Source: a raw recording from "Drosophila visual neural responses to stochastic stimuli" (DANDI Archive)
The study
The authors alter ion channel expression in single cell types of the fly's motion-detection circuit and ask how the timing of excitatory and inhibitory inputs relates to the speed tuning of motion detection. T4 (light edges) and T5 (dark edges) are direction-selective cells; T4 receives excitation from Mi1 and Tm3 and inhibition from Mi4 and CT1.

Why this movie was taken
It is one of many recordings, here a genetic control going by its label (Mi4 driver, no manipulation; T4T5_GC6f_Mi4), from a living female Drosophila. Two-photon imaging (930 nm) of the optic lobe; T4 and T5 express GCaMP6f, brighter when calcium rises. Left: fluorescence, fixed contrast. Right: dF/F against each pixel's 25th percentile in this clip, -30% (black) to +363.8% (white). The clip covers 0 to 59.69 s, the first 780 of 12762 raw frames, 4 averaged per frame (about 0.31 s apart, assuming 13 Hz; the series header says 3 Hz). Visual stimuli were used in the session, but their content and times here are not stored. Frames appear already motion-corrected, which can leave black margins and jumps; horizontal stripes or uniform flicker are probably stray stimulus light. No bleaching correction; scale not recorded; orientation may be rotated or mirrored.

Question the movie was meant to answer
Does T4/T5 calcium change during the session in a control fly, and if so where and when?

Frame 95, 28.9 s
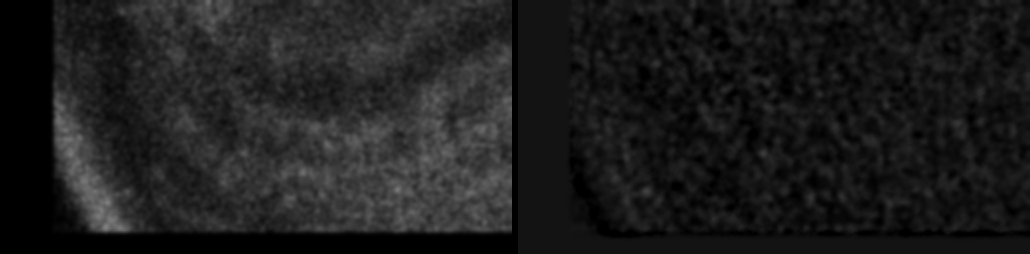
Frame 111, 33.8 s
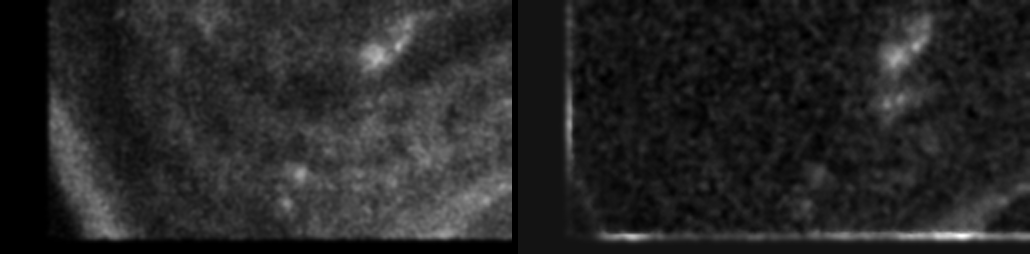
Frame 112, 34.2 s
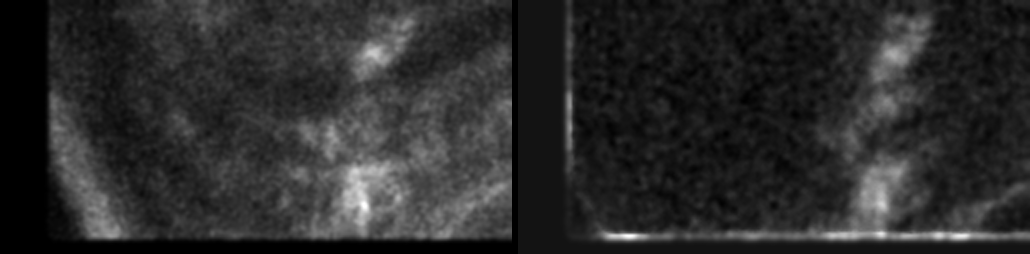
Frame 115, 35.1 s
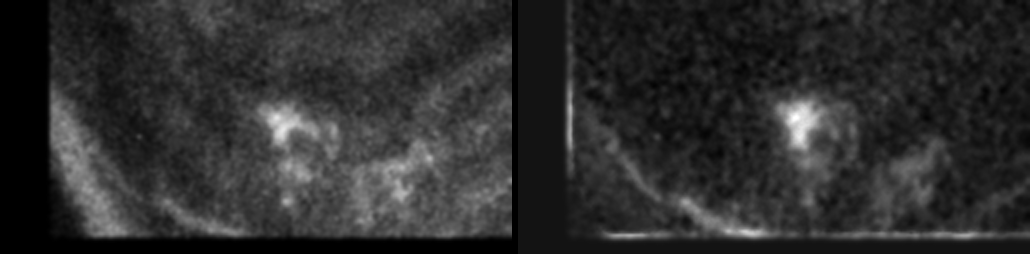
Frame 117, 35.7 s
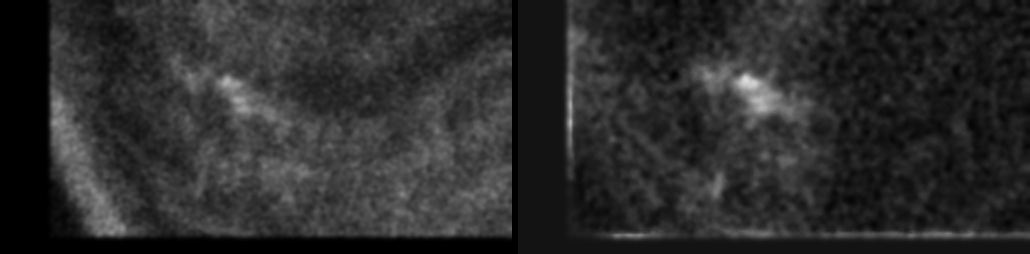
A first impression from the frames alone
Two waves diverge during one light-associated bout: T4/T5 activity in the outer arc moves away from the crescent while the inner wave moves toward it. Seen: active outer-arc processes are two small spots at 33.8 s, a branched group farther from the crescent at 34.2 s, and a weaker group farther still at 35.1 s. Meanwhile the inner-band group steps toward the crescent (34.2, 35.1, 35.7 s). The notes called the 35.1 s outer signal a fading residue of the 34.2 s group, but it is displaced away from the crescent into the territory of the branched group that opened bout one, so this corrects them. The outer arc is also the band that carried the away-going waves of bouts one and two. Established: layers with opposite preferred directions are separate, and one edge should move one way across a single retinotopic map. Inference: there were two edges or an expanding pattern, or an inverted map in another neuropil, or non-preferred and offset responses that only look like a wave.

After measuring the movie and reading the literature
One main wave plus a patch, not two
In one visual event in one fly, most active motion-detector fibres lit up in order toward the same side; the apparent counter-wave was two spots that flickered twice in place plus one patch that lit up almost at once, its far edge a fraction of a second late.

What could not be tested comes first: the stimulus file, unaveraged frames, a repeat of this bout and the anatomical layer are all missing, so cause is inferred.

T4 and T5 cells report the direction of moving light or dark edges, and their terminals form a map of visual space. One edge should cross that map in one order. The first reader saw an outer band apparently running against an inner band.

The sightings are real. Two spots at 33.8 s stand about ten standard deviations above noise. A branched group follows at 34.2 s, and the remnant at 35.1 s lies about 13 pixels further from the crescent and partly resembles the bout-one opening group (r 0.54). Image shifts were under a pixel.

They do not add up to a counter-wave. In bout three, 6 of 7 significant non-overlapping windows run toward the crescent; the one exception is the patch itself. The two spots fall silent and fire again in place. The outer band left of the patch advances toward the crescent at about the inner wave's rate by a robust fit, although the least-squares fit is weaker and the deepest strip is mixed. The patch has an outward gradient roughly four times flatter than the inner wave; it shrinks to near zero at a low threshold, yet simulation says 0.16 frame per 10 pixels is not simple averaging error. The remnant is displaced because the far edge of the patch rises later and fades more slowly.

Averaging four frames could hide order within a frame, but simulated waves at the inner speed survived it. The simulation assumed simple kinetics. Unequal decay, viewed as selected stills, can make a patch look as if it travels.

Background light is higher after bouts one and three and back down after two and four, in two of three areas checked. Waves run away from the crescent in bouts one and two and toward it in three and four. The opening patch is strong in 3 of 3 light-rise bouts and absent in 2 of 2 light-fall bouts. I infer light and dark edges in two directions, with a light-onset response where the edge starts or the screen brightens.

In two other control flies, 17 of 17 significant windows in the matching bout follow the main direction, with five more not significant; three further movies could not decide. The conclusion covers these three control flies and one bout each.

The source paper could not be opened. The nearest opened paper already uses four-direction edges and reports T4 flash responses. What remains is a weak gradient worth rechecking.

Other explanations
(1) Two edges, or an expanding pattern, with the second edge confined to the patch: about 15%. For: the outward gradient; a patch far from the wave start in bouts 1 and 5; light over the right thin arc from frame 108. Against: left outer band runs the other way; the gradient is about four times flatter than the inner wave; no opposing slope in two controls.
(2) Vertical-direction layers answering another part of the stimulus: about 10%, untestable without layer identity.
(3) Inverted map in another neuropil: about 3%. Against: in bouts 1 and 4, where both bands were measured, they run the same way.
(4) Motion or display artefact: about 2%. Shifts under 1 px; spots z about 10 or more.
A fixed latency gradient in the onset response is part of the best explanation: bouts 1 and 5 show +0.18 and +0.17 frame/10 px (Theil-Sen), but the bout-1 edge itself runs that way, so those bouts do not separate a fixed gradient from motion.

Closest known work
Nearest opened: PMC13211874 (passages). T4/T5 recordings start with ON and OFF edges in four directions to pick out terminals, and T4 responds to full-field flashes. Same: probable stimulus class and ON responses without motion. Differs: the passages read give no order along a band.
PMC5582866 (passages opened): four lobula plate layers by direction, ON/OFF edges, responses to single-column flicker. Differs: no wave order in what was read.
PMC6797552 (opened): front-back inversion between medulla and lobula, none to lobula plate; bears on the inverted-map rival.
PMC5047565 (opened): direction regions of the lobula plate; no timing along the map in the passages read.
PMC10522332 (opened): three screens over 270 degrees, T4/T5 sorted by light and dark edges.
PMC8769539 (not opened; abstract opening only): T4/T5 populations and optic flow.
Left as new: nothing firm; only the weak outward gradient in the patch.

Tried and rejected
First regression of the right group (+0.02) included dim tiles contaminated by the right thin arc; redone with a 0.7 dF/F floor, three thresholds and bootstrap. Overlapping local windows were replaced by non-overlapping ones. Centroid drift rejected as a motion test, since unequal decay moves a centroid. Bout 1 in the main movie mixes directions (4 positive, 3 negative windows): one negative is patch against wave, two lie near the crescent, so opposite local order does exist there and was not pursued. An early patch in the other controls' bout 1 was looked for; the traces were mixed with the plateau and are not claimed.

